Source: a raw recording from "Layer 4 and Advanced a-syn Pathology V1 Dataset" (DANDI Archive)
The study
Alpha-synuclein preformed fibrils, which seed Lewy-like aggregates, were injected into mouse primary visual cortex (V1). Neuronal calcium was then imaged there in vivo, to follow layer 4 activity at 3-6 months after injection and, in another mouse line, activity at an advanced stage of pathology.

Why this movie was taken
It is one of many runs in that collection, not chosen for what it shows. Live Scnn1a-Cre:GCaMP8s mouse 1152, V1, 4 months after injection; the file does not say whether it received fibrils or was a control. Two-photon imaging of GCaMP8s, a calcium indicator mainly in layer 4 excitatory neurons; it brightens when they fire and does not label aggregates. The run is labelled DG, read as drifting gratings; stimulus times are not stored. Left: fluorescence. Right: the same field as dF/F above each pixel's 30th percentile in this clip, black 0% to white +83%; fine speckle is noise, embossed edges are tissue motion. The clip is a 59.6 s excerpt: 150 frames, 0.4 s apart, each averaging 4 raw frames taken at 10 Hz, rigidly aligned and smoothed. Brief events are blurred in time. Spatial scale and depth are not given; orientation may be rotated or mirrored.

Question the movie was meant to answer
Which labelled cells change in calcium during the visual stimulation run, when, and how are these changes distributed across the field and over time?

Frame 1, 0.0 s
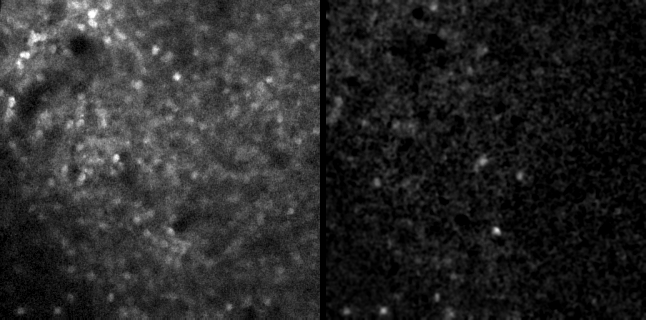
Layer 4 excitatory neurons of primary visual cortex receive thalamic visual input and pass it mainly to layer 2/3, while recurrent excitation and local inhibition shape the size and timing of their responses. When one of these cells fires, calcium enters through voltage-gated channels and binds GCaMP8s, which brightens and then dims as pumps and buffers clear the calcium. In mouse V1, neurons preferring different orientations are largely intermixed, so a drifting grating should recruit a scattered subset of cells. The experiment asks whether seeded alpha-synuclein pathology alters that activity; this mouse's treatment is unknown, and aggregates would not be visible.

Many small labelled somata sit in a haze that is probably neuropil, their dendrites and axons, interrupted by dark unlabelled gaps that are probably blood vessels. The brightest somata cluster beside the largest gap, yet most show little dF/F, so their brightness probably reflects indicator level or resting calcium more than current firing. The population is now sparsely active: a handful of separated somata, in the middle of the field and along one edge, stand above their own baselines, with only faint diffuse elevation elsewhere. Whether a grating is driving them or they are firing spontaneously cannot be told.

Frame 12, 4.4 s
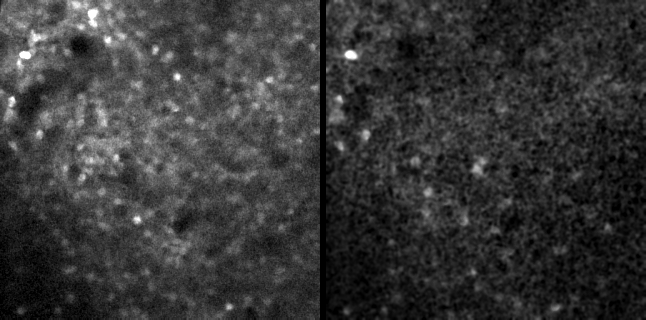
The population passes through a lull and then recruits a different set of neurons. Most somata active at the start fade over about 1.6 s, as does the diffuse signal, which fits calcium being cleared after firing has slowed. In the middle of the field, one soma stays active while its immediate neighbour rises from about 2.4 s, peaks near 3.6 s and dims, so adjacent cells follow different time courses.

Beside the largest vessel-like gap, a soma climbs from about 2.4 s to the strongest dF/F so far, probably through repeated spikes whose calcium adds up. It was already among the brightest cells, so high resting fluorescence there does not mean a cell is unresponsive. Several somata nearby and below the middle have joined by 4.4 s, along with a diffuse rise that may be neuropil input, from a grating or from arousal. The small vessel-like gap keeps its contrast through the rise, so a focus shift explains it poorly.

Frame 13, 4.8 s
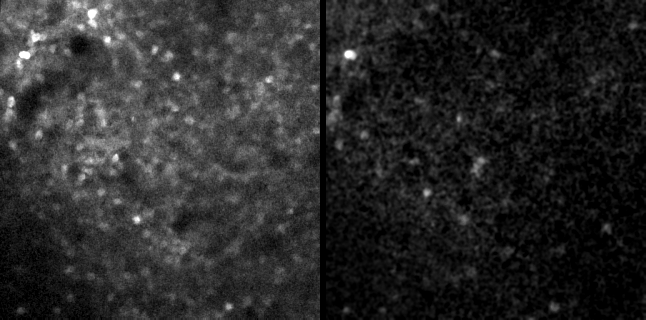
The shared, diffuse activity subsides while the most active neurons hold their calcium. Within 0.4 s the background dF/F falls across much of the field, yet the soma beside the largest vessel-like gap stays near its peak and the bright soma below the middle persists. The haze probably reflects summed calcium in many dendrites and axons, so it could drop quickly if their common input eased. The remaining somata have either kept firing or not yet cleared the calcium from their earlier spikes.

In the central pair, the lower soma dims while the upper one holds, so the balance between these neighbours shifts again. Two small spots appear above them, but one is narrower than a soma and both are only one frame old, so new firing is uncertain. The tissue's fine structure stays as sharp as before, so an easing of shared input fits the diffuse drop better than a focus shift.

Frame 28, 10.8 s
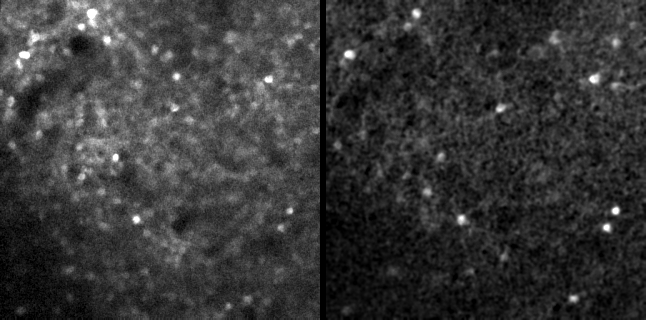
The layer 4 population passes from a quiet phase, with only a few active neurons, into a broader recruitment between 9.6 and 10.8 s. In the quiet phase, the central pair fades, while the soma beside the largest vessel-like gap stays bright. GCaMP8s usually decays much faster than this, so that soma is probably still firing, rather than only clearing old calcium as I allowed earlier. Two neighbours in the lower right take turns: one is up at 6.8 s and dim by 8.0 s, the other is up by 8.8 s, and both are bright by 10.8 s.

At 10.8 s, scattered somata join across the field, with a diffuse rise between them. Shared visual drive or arousal could cause this, with different inputs and thresholds selecting the cells. One new soma has a dark flank, so movement may explain that one. The near-uniform background dips at 5.6 and 8.8 s follow the one at 1.6 s at intervals of 3-4 s. Other grating runs in this dataset carry a 4.0 s background cycle, much weaker in spontaneous runs, so rhythmic visual drive of neuropil is a good candidate. The haze dims over vessel-like gaps almost in proportion, so a brightness component is not excluded.

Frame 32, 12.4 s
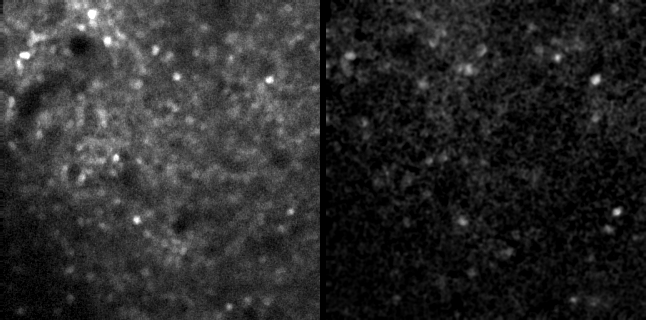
The layer 4 population comes out of its broad recruitment by turnover rather than by shutting down together. The neuron bright in the middle of the upper field at 10.8 s dims within 0.4 s and is nearly gone by 12.0 s, while one below it peaks at 11.2 s and then fades. Two neurons nearer the largest vessel-like gap appear at 11.6 s, one strongest then and the other at 12.0 s. Such staggered, brief transients probably reflect short bursts of spikes, and could arise if a drifting stimulus or recurrent input reached each cell at a different moment.

Other cells follow slower courses: one soma in the upper right and one of the lower-right pair stay bright, probably through continued firing, while the other of that pair dims. The somata beside the largest gap also weaken, ending their long activity. Diffuse dF/F falls, most in the lower field. By 12.4 s, crescent-shaped edges and a blurred small gap suggest movement or focus shift, so the latest small changes are uncertain.

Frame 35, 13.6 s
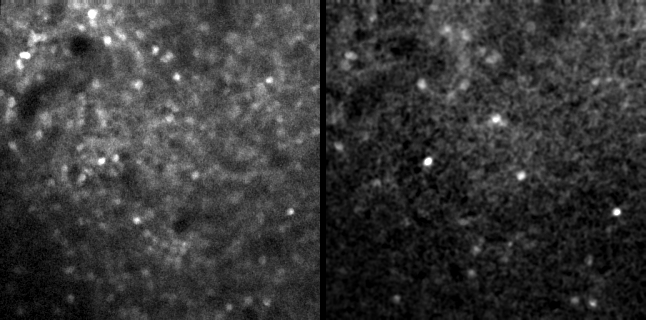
Layer 4 recruits a larger set between 12.4 and 13.6 s, led by a few strongly responding neurons, while several earlier responders fall silent. The number of clearly active somata rises from about 12 to 18. A soma left of centre goes from near baseline to strong dF/F within 0.4 s, at 12.8 s, and stays high, which suggests a burst followed by continued firing. A central neuron starts in the same frame but climbs more gradually, and a third above it is faint at 13.2 s and bright at 13.6 s. These cells are well separated, consistent with intermixed stimulus preferences, though spontaneous firing remains possible.

The upper-right soma fades over 1.2 s, probably as its firing tapers and calcium is cleared. In the lower-right pair, one neuron brightens further while its neighbour returns to near baseline, so proximity again does not impose shared activity.

At 13.6 s, diffuse dF/F rises, mainly in the upper field and less over the vessel-like gaps, so neuropil probably contributes. The small gap keeps the same contrast before and during the rise, so a focus shift explains it less well.

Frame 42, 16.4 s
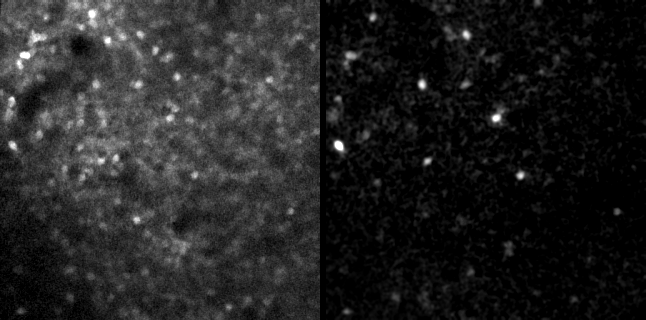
Layer 4 reaches its broadest activity so far, with about 26 somata up near 14.4 s, then passes strong activity from neurons left of centre and in the lower right to cells around the largest vessel-like gap. The first two stay bright until about 14.4 s, then dim gradually, the lower-right one almost to baseline, probably as firing slows and calcium is cleared. A soma at the field edge below the gap climbs from 14.4 s and stays strong from 15.6 s. One in the upper field is bright by 15.2 s, and another nearer the gap strengthens at 15.6 s. These staggered starts suggest separate drives, perhaps different stimulus preferences, rather than one synchronous volley.

Two central neurons bridge the handover: the lower peaks around 14.4-14.8 s and declines slowly, while the upper stays bright, probably through continued firing.

At 16.4 s, diffuse dF/F falls abruptly across the whole field, including over vessel-like gaps, while several somata remain bright. Fine structure does not blur, and the drop comes close to the expected turn of the roughly 4 s cycle, so neuropil losing shared visual drive is plausible. A brightness change could add to it, because the gaps dim too.

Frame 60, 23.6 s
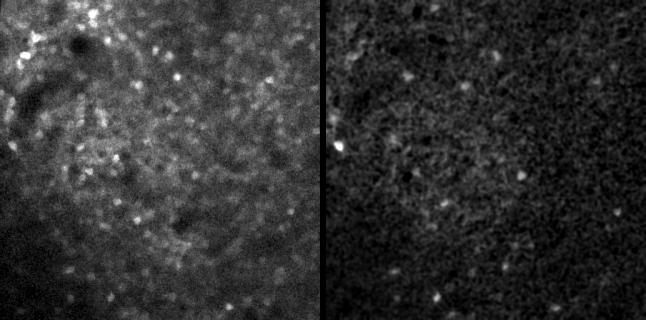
Layer 4 activity thins to a small set of neurons, then starts to spread weakly again. By 17.6 s diffuse dF/F has reached a trough across the whole field, continuing the repeated dips of the haze, so reduced common input to neuropil probably contributes. The upper and central neurons dim relative to others, probably because their firing tapers.

The soma at the field edge below the largest vessel-like gap stays strong throughout, apart from a dip near 21.2 s, then recovers by 23.6 s. Such persistence suggests repeated firing, since GCaMP8s should clear sooner. A neuron right of centre is similarly sustained. The lower-right neuron that had faded by 16.8 s is re-recruited at 18.0-18.8 s and stays up to about 22.8 s, so it fires in separate bouts. Others are briefer: one left of centre peaks near 20.4 s and fades, and one in the lower field peaks near 21.2 s.

By 23.6 s several upper somata are weakly up, and diffuse dF/F has returned, mostly in mid-field, so neuropil may contribute. New dark spots beside cells make movement a possible part of this.

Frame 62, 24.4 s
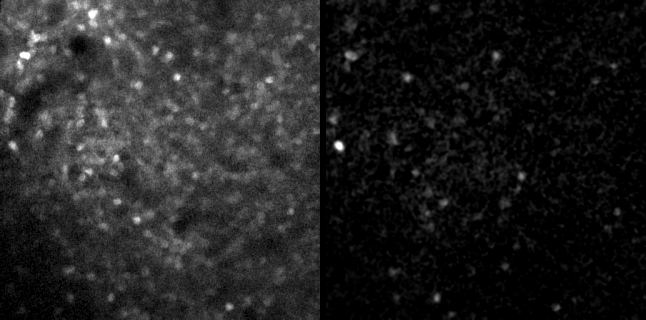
Layer 4 keeps a sparse set of neurons active while the diffuse rise seen at 23.6 s collapses. Most of the loss comes between 24.0 and 24.4 s and reaches the whole field, at about the same point of the roughly 4 s background cycle as the drop near 16.4 s. Fine structure does not blur as the haze falls, so a shared pause in neuropil input is more likely than a focus shift, although a brightness change cannot be excluded. A faint mid-field haze remains, so some neuropil activity there is still possible.

The soma at the field edge below the largest vessel-like gap hardly changes, so its calcium is probably maintained by continued firing. Two of the weakly active upper neurons also hold through the background drop, which makes their recruitment more convincing. A third, between them, fades to near baseline, and the neuron right of centre weakens, though the general drop may exaggerate both declines.

Beyond the gap, a soma in the bright cluster strengthens at 24.0 s and persists. It may have begun firing, but its signal was a curved smear at 23.6 s, so settling tissue could also have sharpened it.

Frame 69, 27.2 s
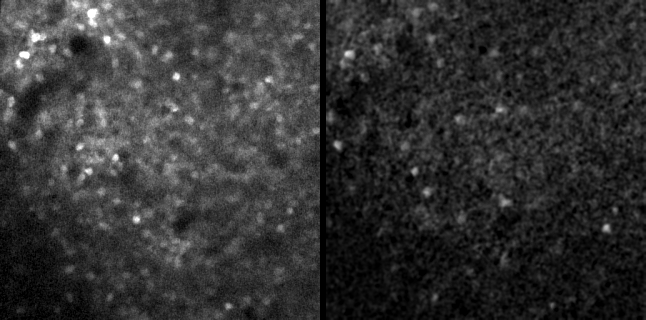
Layer 4 activity again passes between neurons. The soma at the field edge below the largest vessel-like gap, strong for about 10 s, stays high until 25.2 s and then dims in steps, probably as repeated firing slackens and calcium is cleared. The neuron right of centre and one in the lower field also fade.

Two neighbours left of centre strengthen together by 25.6 s and remain up, so nearby cells can share activity as well as alternate, perhaps through common input or similar preferences. In the lower right, one neuron builds from 25.2 s to a sustained response while its neighbour weakens. The soma in the bright cluster beyond the gap remains active, making firing likelier than settling tissue alone.

Diffuse dF/F rises from 26.8 s, mainly above and right of centre, while the largest gap stays dark, so neuropil probably contributes. An upper soma becomes ring-like and a new central one has a dark flank, so both changes may be movement.

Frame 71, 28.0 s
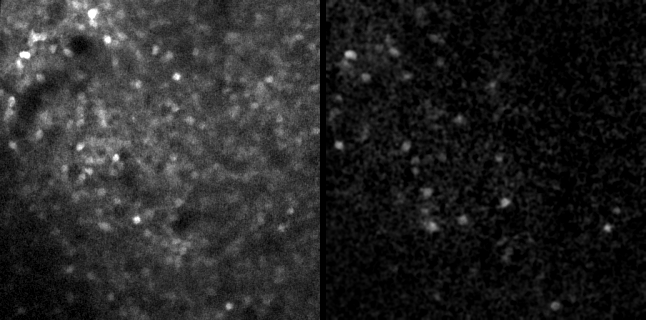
Layer 4 activity turns over locally as the broad rise subsides. Diffuse dF/F falls over 0.8 s, most completely in the right half, while a weak haze remains left of centre and near the largest vessel-like gap. This uneven loss probably reflects declining neuropil calcium, since the tissue's fine structure is at its sharpest by 28.0 s and a focus shift would blur it.

The two neighbours left of centre now part: the upper dims sharply by 27.6 s while the lower stays active, so whatever input they shared no longer holds them together. Below them, one soma emerges at 27.6 s and is clear by 28.0 s, and another nearby strengthens, probably as firing begins or quickens. A soma near the lower edge also rises across both frames.

The active neurons beyond and below the gap, right of centre and in the lower right persist through the background drop, consistent with continued firing. The dark-flanked central spot is nearly gone by 27.6 s, making movement likelier for it. Small spots newly visible near the gap remain uncertain.

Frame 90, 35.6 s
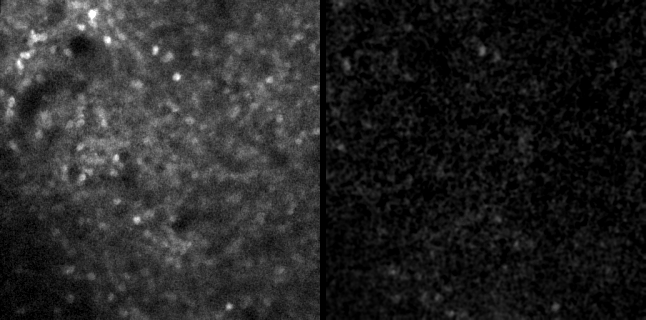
Layer 4 falls from scattered, shifting activity into the most complete quiet seen so far. A last burst comes by 29.2 s, when the bright soma in the lower middle rises to strong dF/F and a short column of neurons left of centre strengthens. By 30.4 s these weaken, and the neurons right of centre and below the largest vessel-like gap are near baseline. The clearly active somata drop from about 13 at 29.6 s to 2 at 31.2 s, probably because firing stopped and calcium was cleared. Lower arousal, or gratings that few of these cells prefer, could cause this.

Two neurons escape the lull. One beyond the gap, weak at 28.0 s, is strong at 32.0-33.2 s, then fades by 35.6 s; another near the lower edge re-emerges at 32.0 s and is weak by 35.6 s. Both probably fire independently of the silent majority.

The background dips at 30.4 and 33.2 s but returns between and after, while most somata stay quiet. In layer 2/3, neuropil responds to gratings more reliably than neighbouring somata [PMC5519560], so visual input may still arrive without recruiting these cells, although a brightness change could produce the same haze. The bright-cluster soma splits into crescents at 30.4 s, so movement may explain more of its earlier persistence than I allowed.

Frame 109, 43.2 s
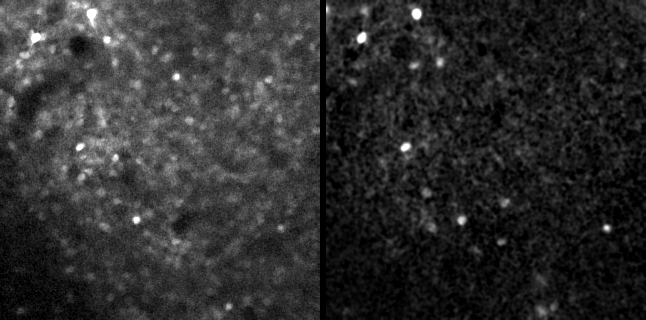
Layer 4 comes out of its quiet in steps, ending with a near-synchronous volley. A soma left of centre leads: it switches on at 36.8 s, nearly lapses at 39.6-40.4 s, and is strong by 42.0 s, probably as separate bouts of spikes add calcium. One cell near the bright cluster instead peaks around 39.2-40.8 s and then fades, consistent with a shorter burst.

At 40.8-41.6 s, five neurons scattered through the lower field and the lower right rise almost together, although the background is still near a trough, so firing is likelier than a brightness change. Four of them, including the bright neuron below the middle and the one far to the right, were also active together around 27-29 s, so they probably share input or a stimulus preference. Within the bright cluster, one soma switches on at 42.0 s and another strengthens by 43.2 s. Dark spots beside the second leave a focus shift possible.

A grating that suits this group could explain the joint start, while the leading soma and the later bright-cluster cells show that drive is not common to all. Background haze vanishes from the upper field at 36.8 s and returns by 38.0 s without matching recruitment, so it remains a poor guide to somatic firing.

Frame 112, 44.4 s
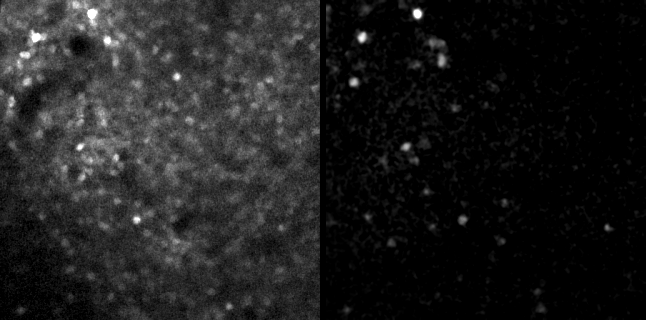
Layer 4 activity shifts toward neurons around the largest vessel-like gap, while those that led the recovery from the lull begin to fade. A soma on the gap's margin, the one that peaked at 39.2-40.8 s and had faded by 43.2 s, climbs again and is clear by 44.4 s even as the background collapses. It is probably firing a second bout about 4 s after its first. Near the bright cluster, one neuron strengthens by 44.0 s while its neighbour fades, again unlike partners side by side. The broad patch above the strengthening cell may be out-of-focus cells or dendrites.

The soma left of centre dims after 43.6 s, and the far-right one dims sooner, probably as firing slackens and calcium clears. The field-wide background drop, steepest after 44.0 s, may exaggerate these declines.

Both strong somata in the bright cluster persist. The dark spots beside the later one vanish by 43.6 s without the cell fading, which makes firing likelier than the focus shift I allowed. A few weak somata, new by 44.0 s, also survive the drop and may be starting to respond.

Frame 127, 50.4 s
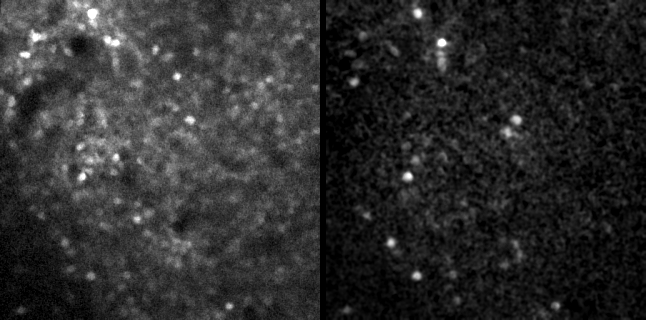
Layer 4 activity thins, then passes to a new, widely spaced set of neurons. By 46.4 s most earlier responders have weakened. In the bright cluster, one of the two strong somata fades almost to baseline by 48.4 s, while the other stays up but dims, probably as firing slows.

Left of centre, the soma that led the recovery from the lull fades as a neuron just below it goes from faint at 47.2 s to strong at 48.4 s. Near the bright cluster, a compact soma emerges from the broad patch at 47.2 s and becomes very bright by 49.6 s, so the patch probably included this cell. The streak beneath it was active earlier and dims as the soma brightens at 48.4 s, so it is more likely other cells than its dendrite.

Both new cells strengthen as the background collapses, which favours firing. Two neighbours right of centre then brighten together by 50.4 s, perhaps through shared input, while one lower-field neuron builds gradually and another rises late. Such staggering again suggests cell-specific drive.

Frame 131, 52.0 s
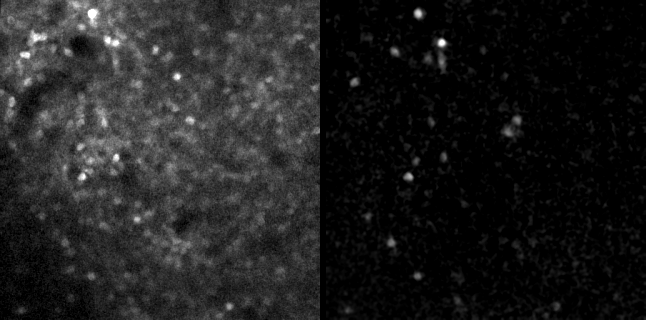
Layer 4 recruits little that is new and narrows to a few sustained neurons. The trio right of centre shows how local this is: a third soma beside the active pair emerges at 50.8 s, is clear at 51.2 s and almost gone by 52.0 s, consistent with a short burst. The pair outlasts it but weakens, the upper cell dimming in raw fluorescence too, probably as firing slackens and calcium is cleared.

The neuron left of centre and those in the lower field also fade, though the field-wide background drop after 50.8 s exaggerates this. The compact soma near the bright cluster stays very bright, probably through continued firing, although the display limit could hide changes. The streak beneath it weakens meanwhile, again favouring separate cells.

Against the falling background, a soma beside the dark gap in the bright cluster changes from a faint smear to a clear spot. It may be starting to fire, but refocusing could contribute.

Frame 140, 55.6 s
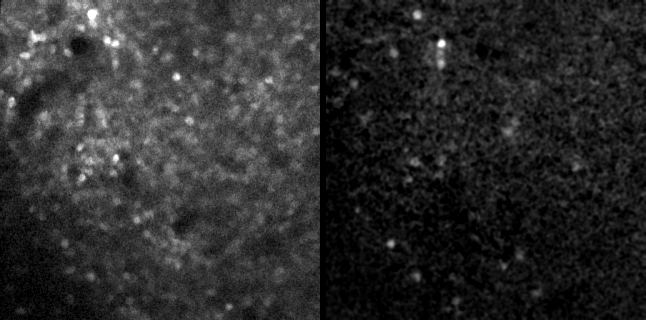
Layer 4 activity narrows further, with little strong new recruitment. The soma left of centre fades and stays weak even when the background rises at 53.6 and 55.6 s, so its firing has probably slowed and its calcium is being cleared. The pair right of centre is also weak at 53.6 s despite the brighter background; the lower cell partly recovers by 55.2 s, perhaps with a few further spikes.

The compact soma near the bright cluster and one lower-field neuron persist through every background swing, consistent with continued firing. Beneath that compact soma, the streak strengthens after 53.2 s and its lower end becomes a distinct spot by 55.6 s, supporting a separate cell beginning to respond.

The soma beside the gap in the bright cluster stays modestly above its immediate surroundings through both background troughs and peaks, which supports the firing suggested at 52.0 s. The background swings reach most of the field without blurring fine structure, so they are probably shared neuropil input, with a brightness component possible. Weak spots in the right half by 55.6 s are only tentative recruits.

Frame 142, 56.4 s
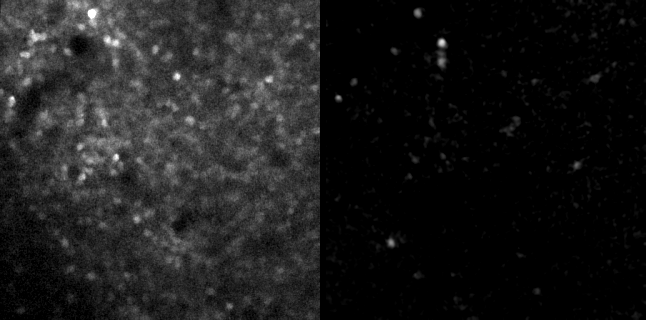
Layer 4 shows little new recruitment, and a few neurons carry their activity through another collapse of the background. Diffuse dF/F drops abruptly between 56.0 and 56.4 s, over both tissue and vessel-like gaps, about 4 s after the trough at 52.4 s. Such spacing fits neuropil following a repeating visual drive, although dimming over the gaps means a brightness change could contribute. The compact soma near the bright cluster, the spot beneath it and one lower-field neuron remain up, consistent with continued firing. The spot's survival strengthens the case for a separate active cell.

One neuron runs against the drop: a soma at the field edge beside the largest gap goes from near baseline to weak at 56.0 s and clear at 56.4 s, probably as it starts firing, though small movement could contribute. Of the tentative recruits in the right half, one holds while those in the lower field nearly vanish, so most were probably not sustained responses. The lower cell right of centre breaks into faint fragments, so its partial recovery was probably brief.

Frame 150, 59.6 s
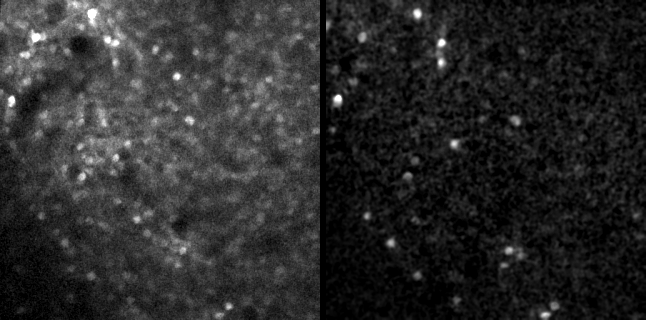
Layer 4 comes out of its sparse phase by recruiting a dispersed set of neurons in sequence, its widest activity since about 14-16 s. Clearly active somata rise from about 9 at 56.8 s to 22 at 59.2 s. A central soma and one beside the small vessel-like gap appear by 57.6 s. One at the lower edge of the field is strong by 58.4 s, as others emerge in the bright cluster and right of centre. Many of these recruits survive the background dip at 59.2 s, so firing is likelier than field-wide brightening, although tissue shift may alter some shapes.

The soma at the field edge beside the largest gap supports the firing suggested at 56.4 s: it first weakens, then brightens abruptly by 59.6 s, probably with a spike burst. A cell below it instead peaks near 58.0 s and fades. Beneath the persistently active compact soma, the spot becomes a strong, distinct cell.

By the small gap, one neuron dims as its neighbour brightens at 59.6 s, another local handover. The continuing roughly 4 s rhythm of the haze makes visual drive a likely contributor, but without grating times and directions no single cell's start can be assigned to a stimulus or to arousal.

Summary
Layer 4 excitatory neurons receive thalamic input and recurrent excitation, and local inhibition limits their firing. Spikes admit calcium, which brightens GCaMP8s until the cell clears it. Here activity stayed sparse and kept changing hands. After an early lull, scattered neurons joined from 2.4 s, and a broader recruitment at 9.6-10.8 s ended by turnover. A denser wave of starts from 12.4 s gave the widest activity, about 26 somata near 14.4 s; strong activity then moved toward the largest vessel-like gap, where one edge soma stayed strong from about 15.6 to 25.2 s. After a last burst near 29.2 s, most neurons fell quiet by 31.2 s, though two stayed active or re-emerged. Recovery began with one soma at 36.8 s, and a group in the lower field joined almost together at 40.8-41.6 s. New sets followed at 48.4-50.4 s, activity narrowed until about 56 s, and another staggered recruitment reached about 22 somata by 59.2 s. The diffuse background rose and fell with a 4.0 s component throughout. Persistent cells probably fired repeatedly.

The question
The movie answers this partly. Compact somata clearly change calcium: neurons left of centre, mid-field and in the lower right at 13.6 s; edge, bright-cluster and lower-right cells at 27.2 s; cells near the bright cluster, right of centre and in the lower field at 50.4 s; and a partly overlapping set at 59.6 s. Active cells are dispersed. Their starts are mostly spread over seconds, with some near-joint starts, and activity lasts from about a second to more than 15 s. Visual drive probably contributes: the background, and on average the somata after their surroundings are subtracted, carry a 4.0 s cycle. The same cycle appears at nearly the same time within the run in three other grating runs, two of them from other mice, and is much weaker in two spontaneous runs. It accounts for only about a fifth of the background variation here. Because the haze over vessel-like gaps scales almost in proportion, a brightness component is not excluded; screen light leaking in is unlikely, as it would add equally everywhere. Grating onsets and directions are missing, so no single cell's response can be assigned. Nor can the movie show an alpha-synuclein effect, since treatment is unknown. Weak or edge-shaped changes remain uncertain because of movement.

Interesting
Some neurons hold high calcium for more than 10 s, including the compact soma near the bright cluster from 49.6 s to the end and one bright-cluster soma from 42.0 s to the end, while the lower-right soma re-fired over about 15 s. Isolated transients here halved in about 1-4 s, so repeated responses are likelier than one slow decay, though weakened inhibition or slow clearance could add. I am fairly sure of the persistence, not its cause. Targeted electrical recording during imaging, compared between fibril and control mice, would separate these.

Four neurons in the lower field and lower right were active together around 27-29 s and again from 41 s, while immediate neighbours often alternate, as in the lower-right pair around 6.8-8.8 s. Shared preference for one grating, or a recurrently connected group, could explain the repeat. I am moderately confident: sideways movement is far smaller than a soma, but two repeats are few. Many stimulus-timed repeats would test it.

One upper-field soma stays among the brightest through the clip, yet shows little dF/F. It may have high indicator expression, raised resting calcium or steady firing hidden by the baseline. The cause is uncertain. A calcium-insensitive reference label, longer recordings and later histology for aggregates could distinguish these.

